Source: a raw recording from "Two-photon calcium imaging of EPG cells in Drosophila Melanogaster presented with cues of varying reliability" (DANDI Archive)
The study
The authors image EPG neurons, the head-direction (compass) cells of the Drosophila central complex, while flies receive direction cues of varying reliability. They ask how cue reliability shapes the head-direction signal and how cues are combined and learned.

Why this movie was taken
It is one of many recordings, not chosen for what it shows. A head-fixed adult female (fly 19, 60D05/GCaMP7f) walks on an air-supported ball with a bright stripe in closed loop. Gain is inverted (stripe moves the wrong way when the fly turns) until 19.8 s, the end of an 800 s block, then normal. Cumulative ball heading: 30° at 4.5 s, 169° at 6 s, 361° at 10.5 s, 589° at 22.5 s, 541-629° until 48 s, 724° at 55.5 s, 655° at 58.5 s. Two-photon imaging of the protocerebral bridge, which runs across the frame; each half maps the full circle of directions. GCaMP7f brightens with calcium. Top: fluorescence, mean of 12 planes. Bottom: rise above each pixel's 20th percentile in this clip; leftover brain movement also shows there. 183 frames, 0-59.46 s, about 0.33 s apart, three volumes averaged per frame; motion-corrected in plane, smoothed, fixed contrast. Rotated 90°, possibly mirrored; depth is lost. Scale not recorded. Stripe and fly are not visible.

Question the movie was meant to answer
Where is EPG activity in the bridge over time, and how, if at all, does it relate to the fly's turning before and after the gain switch?

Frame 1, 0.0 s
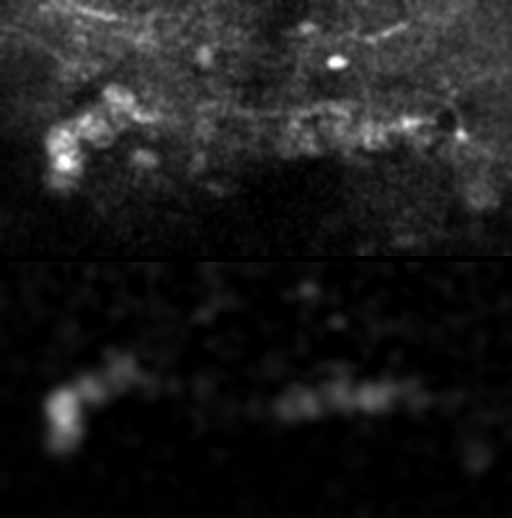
EPG neurons carry the fly's sense of direction. From other work, each has dendrites in one wedge of the ring-shaped ellipsoid body and sends an axon to one glomerulus of the protocerebral bridge. Recurrent excitation and broad inhibition, partly from Delta7 cells in the bridge, keep one group of neighbouring EPGs active. This "bump" in the ring appears as two copies, one per bridge half. PEN neurons push it when the fly turns, while visual ring neurons anchor it through plastic synapses. Under inverted gain, the stripe and self-motion push the bump in opposite directions. The experiment asks which the compass follows, and whether that changes once gain becomes normal.

Now, nearly 800 s into inversion, EPG calcium is already unevenly distributed. It is strongest in the outer glomeruli of one half, fading toward the midline, and forms a weaker, broader band in the inner and middle glomeruli of the other. An outer peak paired with an inner one fits two copies of one direction, because the map runs the same way across both halves. The unequal brightness may reflect depth or labelling rather than activity. The compact bright spot above the bridge shows little rise, so it is mostly steady fluorescence, perhaps a cell body. One frame cannot reveal heading or tracking.

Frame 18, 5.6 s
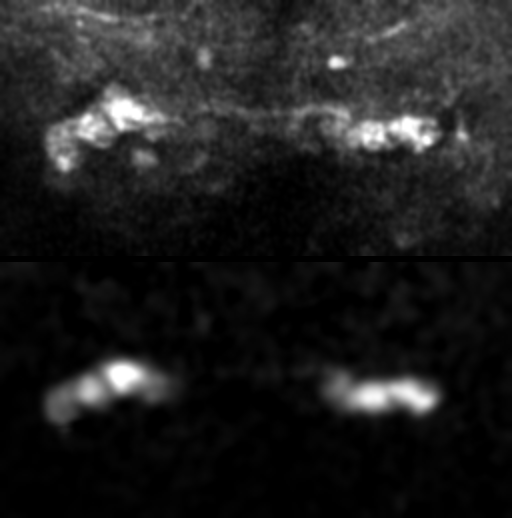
The fly has begun a fast turn, and its EPG bump has both moved and strengthened. During the first two seconds, while the ball turned no more than about 5°, the bump crept roughly one glomerulus in what will become its main direction. It faded to a low near 3 s and had recovered fully by 3.9 s, before the fast turn. So the compass can drift somewhat without turning, perhaps because a weak bump is poorly held. Between 4.6 and 5.6 s, as the ball heading climbed steeply from about 30° toward 169°, peak calcium shifted by roughly one or two glomeruli in both halves: toward the midline in one, toward the outer end in the other. Moving the same way across the bridge supports the two-copies reading. The halves are now similarly bright, so a fixed difference in depth or labelling between them cannot by itself explain the earlier inequality.

PEN neurons, which are driven by turning, probably push the bump and add excitation; in other recordings, EPG bump amplitude also rises with turning speed (PMC9729112). But the inverted stripe moves during the turn too, so this single shift cannot show which signal the compass follows.

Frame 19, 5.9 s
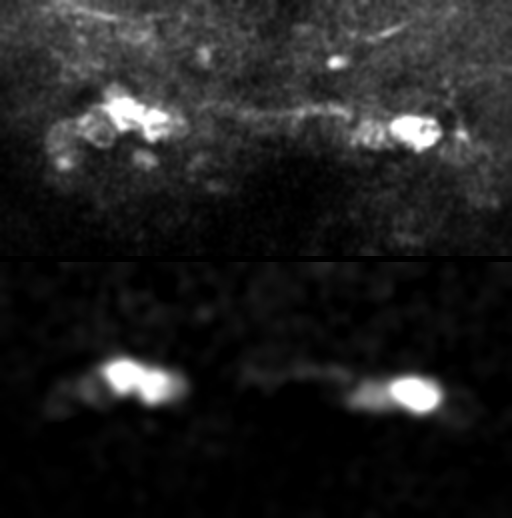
The compass bump keeps rotating in the same direction as the turn continues, and it becomes more concentrated. EPG calcium falls in the glomeruli the bump is leaving, which are the outer ones in one half and the inner and middle ones in the other. It rises just ahead, in the next glomerulus toward the midline and in the outer group of the other half. The peak advances by about one glomerulus or less, passing between neighbours as expected when an attractor bump is pushed rather than jumping to a new place.

The fast loss behind the bump suggests that firing there dropped sharply, probably through Delta7 and ring-neuron inhibition as the leading EPGs strengthened. A faint strand from the midline toward the outer active group also brightens slightly, perhaps active EPG neurites.

One glomerulus represents roughly 45°, and the ball averages about 30° per frame here, so the speed fits the turn. It would fit the oppositely moving stripe equally well, so which signal drives the bump stays open.

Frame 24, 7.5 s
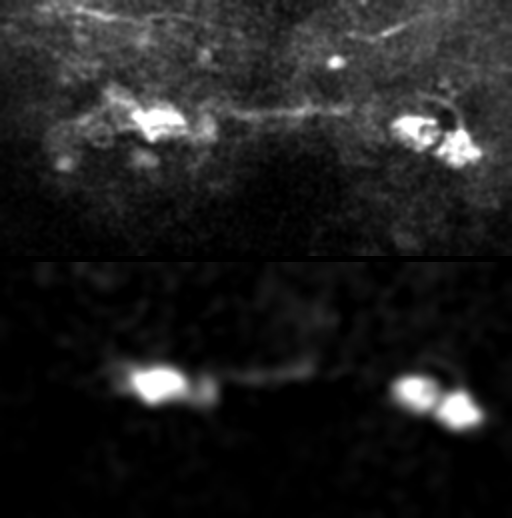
The EPG bump keeps rotating the same way, but in two advances with a pause between them. By 6.2 s calcium has drained from the glomeruli behind it, leaving each copy concentrated in one or two glomeruli. It then barely moves until about 6.9 s, held there probably by recurrent excitation while the push weakens. By 7.5 s the next glomerulus outward has risen to match its neighbour, and in the other half the next one toward the midline has begun to brighten.

That second handover is further along in the outer copy. In known anatomy, wedges around the ring project alternately to the two bridge halves, so their maps are offset by about half a glomerulus, which may explain the mismatch. A thin curved process beside the newly active outer glomerulus also brightens, probably a neurite of those cells.

The fly has slowed at the same time: the ball averaged about 93° per second from 4.5 to 6 s but only about 22° per second from 6 to 7.5 s. The bump's advance of roughly 30° over this stretch matches the 33° turned, so the pause probably reflects the slower turn rather than a failure of the compass to keep up.

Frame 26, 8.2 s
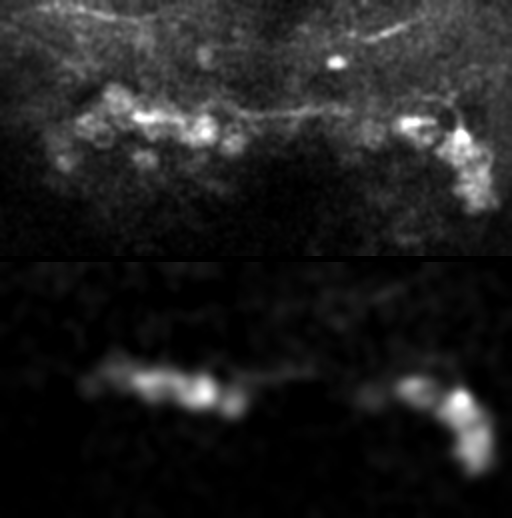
The EPG bump completes its handover, then spreads its activity over more glomeruli as it moves on. At 7.8 s calcium in the trailing glomerulus falls in the outer copy, while the next glomerulus toward the midline in the other half brightens strongly, so the lagging copy catches up. By 8.2 s a further glomerulus lights up ahead in each half, continuing the same rotation. The previously brightest glomeruli dim sharply and each copy covers about four glomeruli instead of two, yet summed calcium across the bridge rises by roughly a quarter. EPG activity has been redistributed, not lost.

Slow GCaMP decay could leave a tail behind a moving bump, but it would not explain the faint rises in glomeruli further back that were quiet at 7.5 s. Local excitation and broad inhibition have probably become less sharply balanced. A weakening of turning input is unlikely, because the fly has sped up again, with the ball averaging about 51° per second from 7.5 to 9 s. Conflict between self-motion and the inverted stripe remains possible. Brain movement in depth is a poor explanation, since the steady spot above the bridge does not dim. This broader state makes the direction less certain, but does not show which cue is winning.

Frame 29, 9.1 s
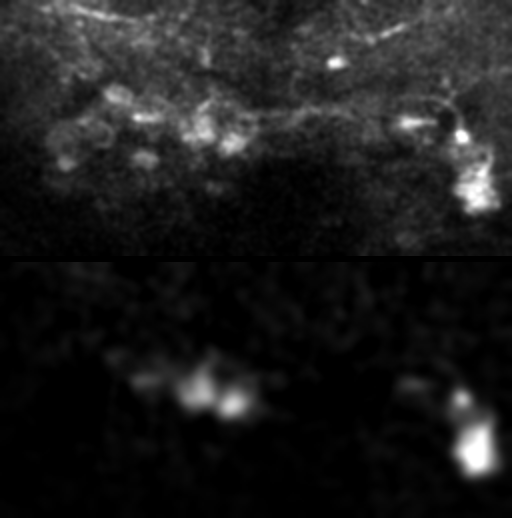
The EPG bump narrows again and completes another step in the same direction. At 8.5 s it is still broad and little changed, but between 8.8 and 9.1 s calcium falls steeply in the trailing glomeruli. The outermost visible glomerulus of one half becomes its clear peak, while in the other half a glomerulus close to the midline rises to match its dimming neighbour. The broad state was therefore brief. Leading EPGs probably gained enough drive to recruit inhibition that silenced those behind.

One copy is centred on a single glomerulus and the other is split between two, as the half-glomerulus map offset predicts; this may partly explain why the outer copy is now brighter.

The bump's centre advances by about 35° from 8.2 to 9.1 s, somewhat less than the roughly 50° expected from the ball's average of 51° per second, so the compass is starting to lag the turn. The outer copy has now reached the end of its half, so further rotation should make it reappear near the midline. The driving cue remains unresolved.

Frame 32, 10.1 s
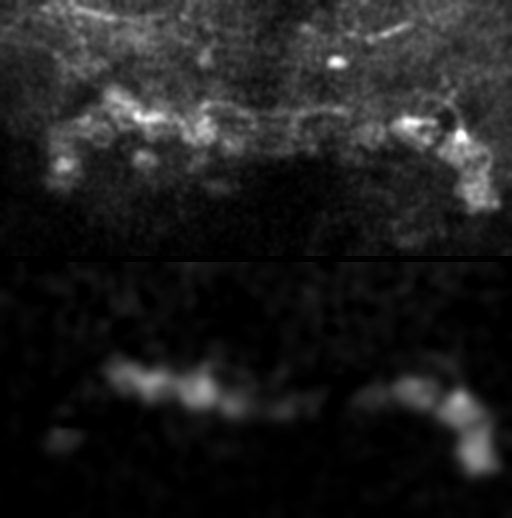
The EPG bump stalls and broadens even though the fly is turning fast. At 9.5 s the leading glomeruli are still bright, but calcium is already rising behind them in both halves. By 9.8 s the outermost peak has dropped sharply, and by 10.1 s each copy is a chain of three or more glomeruli. The brightest point of each copy slips back about one glomerulus, but calcium also appears faintly ahead, so the centre of activity as a whole hardly moves. Summed calcium stays about level, so activity is spread out rather than lost. Slow GCaMP decay cannot make quiet glomeruli brighten, so EPGs on both flanks have probably escaped inhibition as the peak weakened.

The faint rises ahead, near the midline and at the other half's outer end, are where a wrap-around would begin. The ball turns from 278° to 361° between 9 and 10.5 s, about 55° per second, so a pause is unlikely to explain the stall and a reversal could only have been brief. Conflict between self-motion and the inverted stripe is possible; so is a moment when the stripe gives little guidance, but the stripe cannot be seen here.

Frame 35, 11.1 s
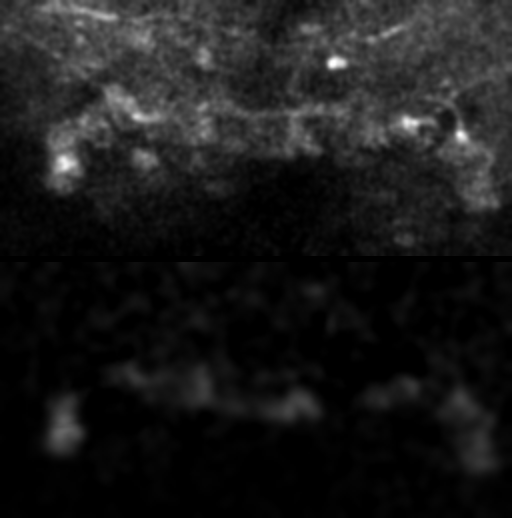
The compass now appears to be wrapping around, supporting the tentative reading of the faint rises at 10.1 s. EPG calcium climbs step by step at the outer end of one half, which becomes the brightest site by 11.1 s. The innermost glomeruli of the other half rise more weakly, mainly between 10.8 and 11.1 s. Meanwhile both trailing chains fade steadily. Opposite ends of each half represent neighbouring directions, so this continues the same rotation around the ring rather than being a jump.

The new bump is much dimmer than before, with leftover calcium behind it. Its EPGs probably receive less turning-related excitation, because the fly has almost stopped turning: the ball gains only 7° from 10.5 to 12 s, after 83° in the previous 1.5 s.

The bump has travelled about 260° since 4.6 s while the ball turned about 330°, so it still trails and lies roughly two glomeruli short of where it was when the fast turn began. It is moving on although the ball is nearly still, as if catching up. An inverted stripe would also have nearly circled the fly, so the driving cue remains unresolved.

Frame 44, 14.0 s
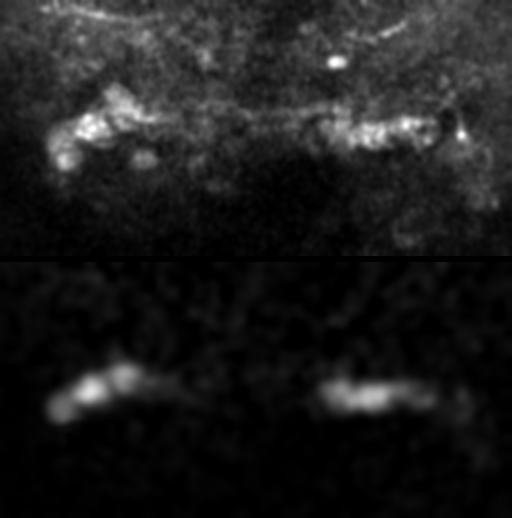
The compass completes the wrap-around begun at 11.1 s, but only after hesitating at the seam. Through 12.1 s EPG activity stays weak and divided: the outermost glomerulus of the far half re-brightens and an inner glomerulus of the other half rises briefly, while the newly lit outer end persists. The first two represent directions just behind the wrap point, so the bump probably straddled it or slipped back.

By 12.4 s the trailing group fades, and by 13.1 s one clear bump re-forms at the outer end of one half and the inner to middle glomeruli of the other. Local excitation and broad inhibition probably settled the competition. This completes the full circle: the bump has advanced about 350° since the fast turn began, close to the ball's 379° from 4.5 to 13.5 s. By 14.0 s both copies have strengthened and moved nearly one glomerulus the same way, each spanning roughly three to four glomeruli.

The ball turned about 41° between 12 and 13.5 s, so renewed turning may have helped restart the bump, but the bump moved about twice as far, making up its earlier lag. The ball is about 9° lower at 15 s than at 13.5 s, so further turning is not an obvious cause of the last strengthening. With gain still inverted, the stripe's influence remains unresolved.

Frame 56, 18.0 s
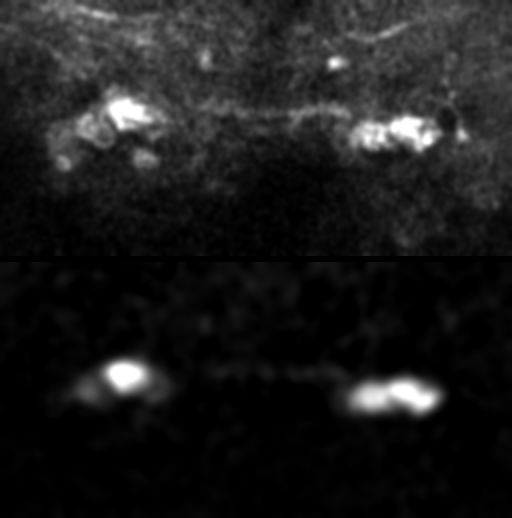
The compass holds one direction for over three seconds, then makes a fast step with a strong surge in activity. From 14.0 to 17.3 s both EPG copies stay on the same peak glomeruli, with only small shifts in weight among neighbours. The fly was hardly turning: the ball read 409°, 400° and 411° at 13.5, 15 and 16.5 s. The closed-loop stripe was then nearly still too, so both cues agreed on no movement, and recurrent excitation with broad inhibition probably sustained the bump.

EPG calcium rises modestly in place by 17.3 s, then the peak moves about one glomerulus by 18.0 s in the same direction as before. Trailing glomeruli drop sharply; one copy concentrates in one glomerulus and the other mainly in two, as the map offset allows.

A real turn accompanies this: ball heading climbs 74° between 16.5 and 18 s while the bump advances about 45°. As near 5 s, rising heading goes with the same direction of bump rotation and a stronger, sharper bump. Turning-driven PEN input probably supplies the extra excitation. Gain is still inverted, so the stripe could set the direction equally well.

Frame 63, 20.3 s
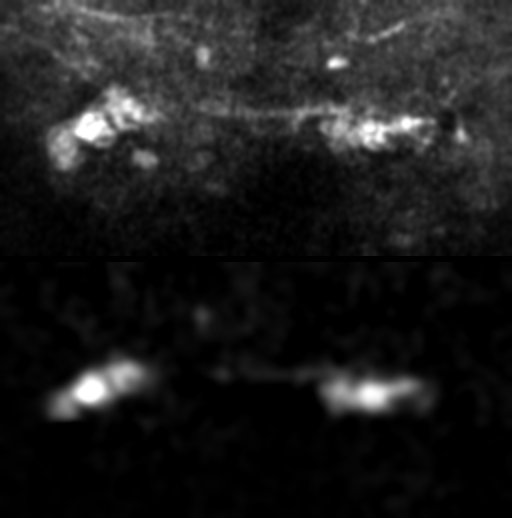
The compass reverses: its EPG bump slips back about one glomerulus, against its earlier rotation, and broadens. At 18.3 s the bump is still edging forward, but from 18.6 s the glomeruli behind it brighten and the leading ones dim. By 19.3 s the peak has changed over in one half and the other half is spread over several glomeruli. After a partial forward flicker at 19.6 s, a further glomerulus behind rises in each by 19.9 s. The shift is orderly, between neighbours in both copies.

The reversal begins more than a second before the recorded gain switch at 19.8 s, so the switch probably did not cause it. Ball heading rises 23° net between 18 and 19.5 s, far more slowly than in the preceding turn, while the bump slips about 40° from its 18.3 s position. A brief counter-turn between those readings could explain it, as could relaxation after the turning push fades or a shift in the balance between stripe and self-motion.

About half a second after the switch, the bump has not jumped. It holds the slipped-back position it reached by 19.3 s, slightly more concentrated, too soon to show any effect of normal gain.

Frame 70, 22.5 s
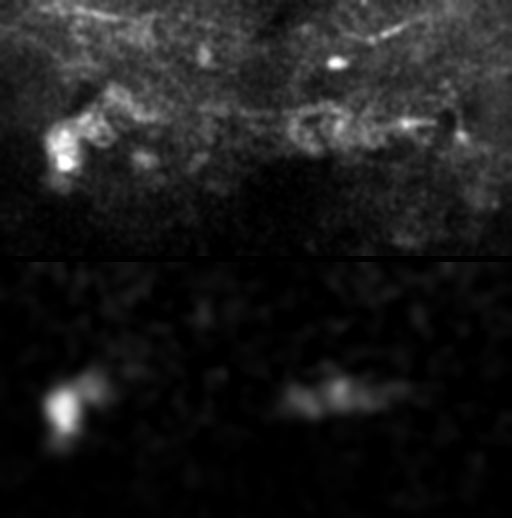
The compass now rotates backward while the fly keeps turning the same way, so the relation seen under inverted gain has flipped. After holding near its slipped-back position until about 20.3 s, EPG calcium drains from the glomeruli left over from the earlier forward position. The next one behind draws level by about 21.6-21.9 s, and by 22.5 s the bump centres on the far outer end of one half and the inner glomeruli of the other. The shift of rather more than one glomerulus takes about 2 s, slower than the steps near 6 s. The inner copy ends as a dim, broad chain.

Ball heading climbs steadily across this period, from 508° at 19.5 s to 557° and then 589° at 22.5 s, while the bump goes back by about 60°. This is therefore not a counter-turn. From 10.5 to 19.5 s, before the switch, the bump advanced about 170° as the ball turned 147°. Normal gain reverses the stripe's movement for a given turn but leaves self-motion unchanged, so the flip suggests that visual ring-neuron input was setting the bump's direction. The slip that began before the switch keeps this tentative.

Normal gain has not reset the bump to a new place; it has changed which way the bump moves.

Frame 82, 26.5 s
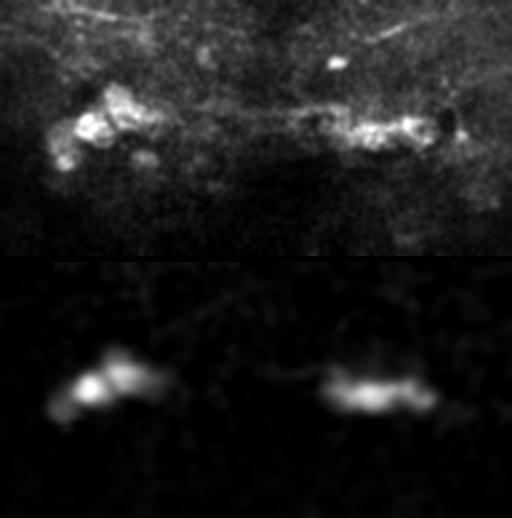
The compass stops drifting backward and begins stepping to and fro, ending more than one glomerulus forward. By 23.2 s both EPG copies have swung back in the original direction: toward the midline in one half, outward in the other. They slip back by 24.5 s, advance again by 25.2 s, and by 26.5 s the outermost glomerulus has faded while EPGs ahead strengthen in both halves. The matched movements fit a bump pushed in alternating directions, or one loosely held and wandering.

The fly's net turning is small: ball heading is 589°, 583°, 584° and 568° at 22.5, 24, 25.5 and 27 s. The bump swings by 30-50°, so it moves more than these readings do; brief turns between them could be missed. What net change there is, slightly falling heading with a net forward bump, again pairs them the opposite way to inversion. Under normal gain the stripe and self-motion agree on direction, so these swings alone cannot show which drives the bump.

Both visits to the inner glomeruli, at 22.5 and 24.5 s, left that copy dim while its partner stayed bright. Weak labelling or depth may dim those glomeruli, so their low signal need not mean low activity.

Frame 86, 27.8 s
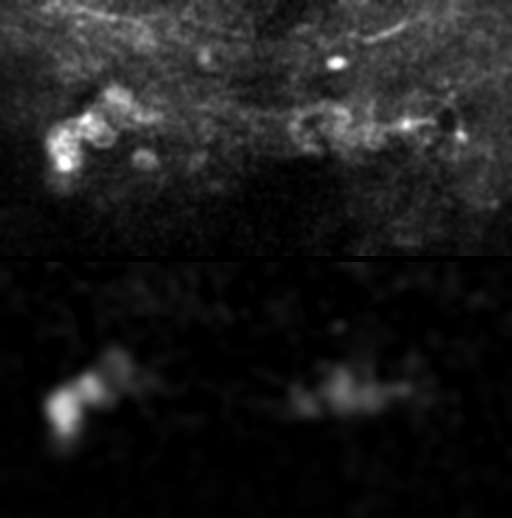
The compass swings backward again, undoing the forward step that ended at 26.5 s, as the fly turns with rising heading. Both EPG copies hold almost still until 26.8 s. By 27.1 s calcium has risen in the next glomerulus behind and begun to drain from the leading ones, outward in one half and toward the midline in the other. The bump pauses at 27.4 s, then hands over by 27.8 s, when the outer end of one half becomes the peak and the other copy reaches the inner glomeruli.

This shift of about one glomerulus takes roughly a second, faster than the drift before 22.5 s. Ball heading climbs from 568° to 606° between 27 and 28.5 s, so the fly turned in the direction that moved the bump forward during inversion, yet the bump went back. That repeats the reversed pairing seen from 20.3 to 22.5 s. Stripe and self-motion now agree, so both ring-neuron and PEN input could be pushing here.

The inner copy again becomes dim and broad, supporting weak labelling or depth at those glomeruli. But its partner's peak also falls somewhat at 27.8 s while the steady spot above the bridge stays bright, so bump activity has probably dropped as well.

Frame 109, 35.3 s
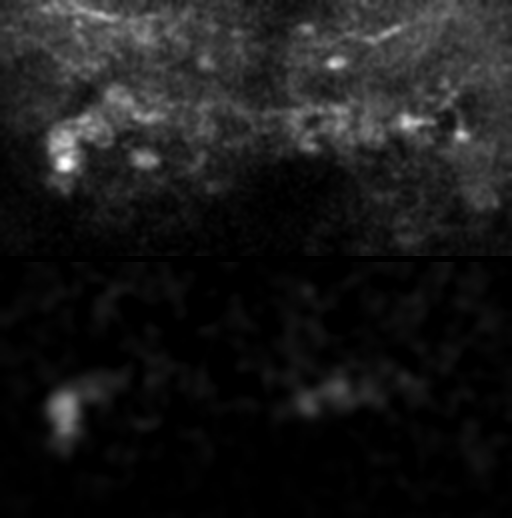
The compass makes one larger swing to the wrap point, then falls nearly silent there as the fly stops turning. The EPG bump first slips further back by 28.1 s, then moves more than one glomerulus forward by about 29.7 s. From 30.4 to 31.0 s it goes back again by roughly one and a half glomeruli: the forward EPGs drain in both halves, calcium extends beyond the 27.8 s peak to the far outer end of one half, and that half's partner lights its innermost glomeruli and, faintly, its own outer end. The bump is therefore sitting at the seam.

From there it fades in place. By 34.0 s one half retains a single dim site and its partner is almost at baseline; at 35.3 s both partly recover within about one glomerulus of the same place. Over this time the ball turns only about 3° (613° at 31.5 s, 610° at 36 s). Loss of turning-related excitation fits, since in other flies EPG bump amplitude is higher at higher turning speed (PMC9729112). A weak memory of direction persists, held by recurrent excitation or by the still-visible stripe. The steady spot above the bridge dims by about 12% by 34.0 s and 20% by 35.3 s, so movement in depth contributes, but it is far too small to explain a loss of roughly 70% in the bridge.

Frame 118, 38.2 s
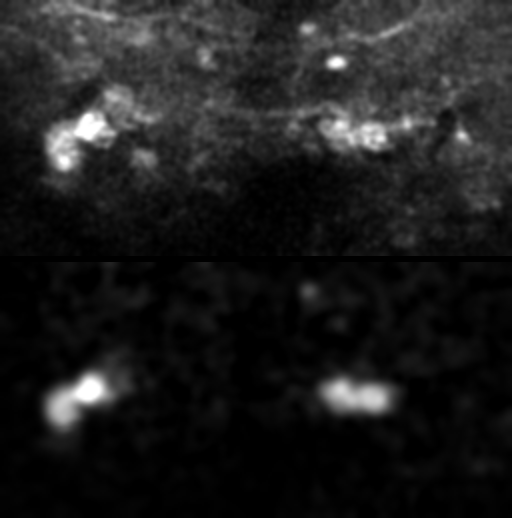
The compass wakes up, wavers around the wrap point, then surges forward as the fly turns the opposite way from its early turns. EPG calcium recovers quickly by 35.6 s, and until 36.6 s the bump shifts to and fro by about a glomerulus, with matched changes in both halves. At 37.2 s it slips furthest back: calcium reaches the innermost glomeruli of one half while that half's outer end lights up, and the partner retreats to its own outer end. These sites represent neighbouring directions, so the bump straddled the seam rather than jumping.

By 37.9 s the far outer end has faded and the bump is moving forward. Within the next 0.3 s both copies sharpen and brighten strongly, about 90° ahead of the 37.2 s position. Ball heading falls by 76° between 37.5 and 39 s. Under inverted gain this forward rotation accompanied rising heading; here it accompanies falling heading. Stripe and self-motion agree under normal gain, so falling heading is the turn for which self-motion too should push the bump forward. The early forward rotation with rising heading therefore ran with the inverted stripe and against self-motion, which points to plastic ring-neuron input overruling PEN input then. The surge again suggests turning adds excitation and sharpens inhibition.

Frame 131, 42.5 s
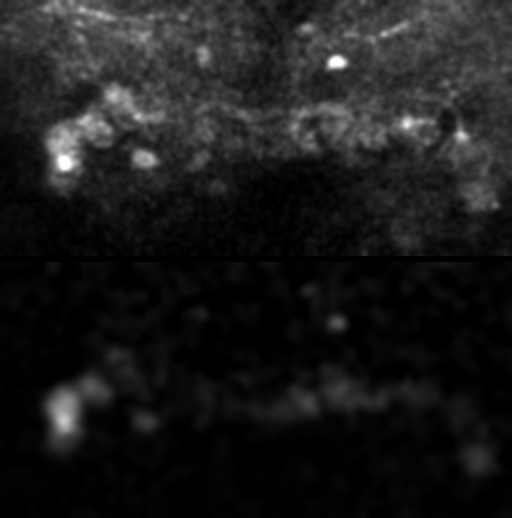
The compass holds its forward direction for about a second, then slips back, recovers and slips again, ending near the wrap point and much weaker. Until 39.5 s both EPG copies stay sharp and edge slightly further forward. By 40.5 s peak calcium has returned to the outer glomerulus of one half, while the other copy dims and spreads toward the midline. Both partly recover forward at 41.2 s, but by 41.8 s the reversal is repeated. At 42.5 s the partner is a faint chain and its half's far outer end glows weakly, as at 37.2 s, consistent with activity straddling the seam.

The fly turns back over this time: ball heading rises 50° between 39 and 40.5 s and 15° more by 42 s. The bump goes back by about one glomerulus in the first stretch and partly further in the second, keeping the opposite pairing of heading and bump. The brief recovery at 41.2 s could be a short counter-turn that the ball readings miss. Activity is strong after the fast turn near 38 s and weakens as turning slows, as expected if turning excites the network. Depth movement could contribute: an isolated spot beside the bridge, whose brightness does not depend on heading, also brightens. More than 20 s into normal gain, no lasting re-anchoring is evident.

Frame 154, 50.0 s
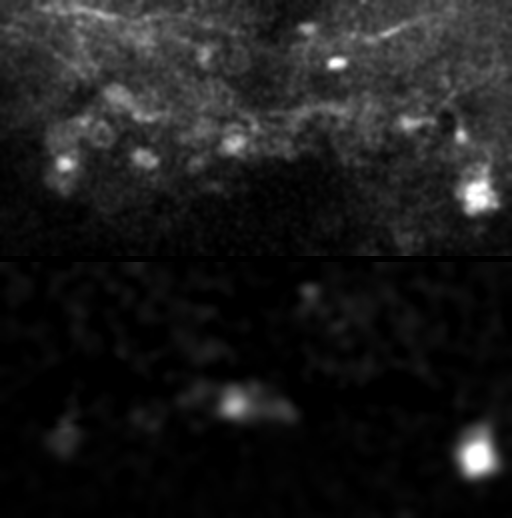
The compass lingers near the wrap point, swaying, then makes one of its fastest shifts since the gain switch, with a strong surge. From 43.8 to 48 s weak EPG activity stays around the far outer end of one half and the inner glomeruli of the other, while the latter half's outer end glows as the bump straddles the seam. It is not still: the bump sways by 30-45° about every 1.6 s, in step in both halves. Ball readings, 1.5 s apart and within 27°, cannot show whether small alternating turns cause this. By 48.7 s both copies have moved forward about one glomerulus.

By 50.0 s that activity has collapsed, and the bump sits at the opposite ends of both halves. The shortest route is backward across the seam, by roughly two to three glomeruli (about 110°) in 1.3 s, and calcium along that route at 49.3-49.7 s supports it.

Ball heading rises 49° between 48 and 49.5 s, so the bump again moves backward as heading rises, the pairing seen since the switch. Turn-driven PEN input and the stripe should agree here. The bump travels further than the ball, so it may also have been correcting an offset between compass and stripe. The paired surge argues against brain movement, and shows that backward swings need not reduce activity.

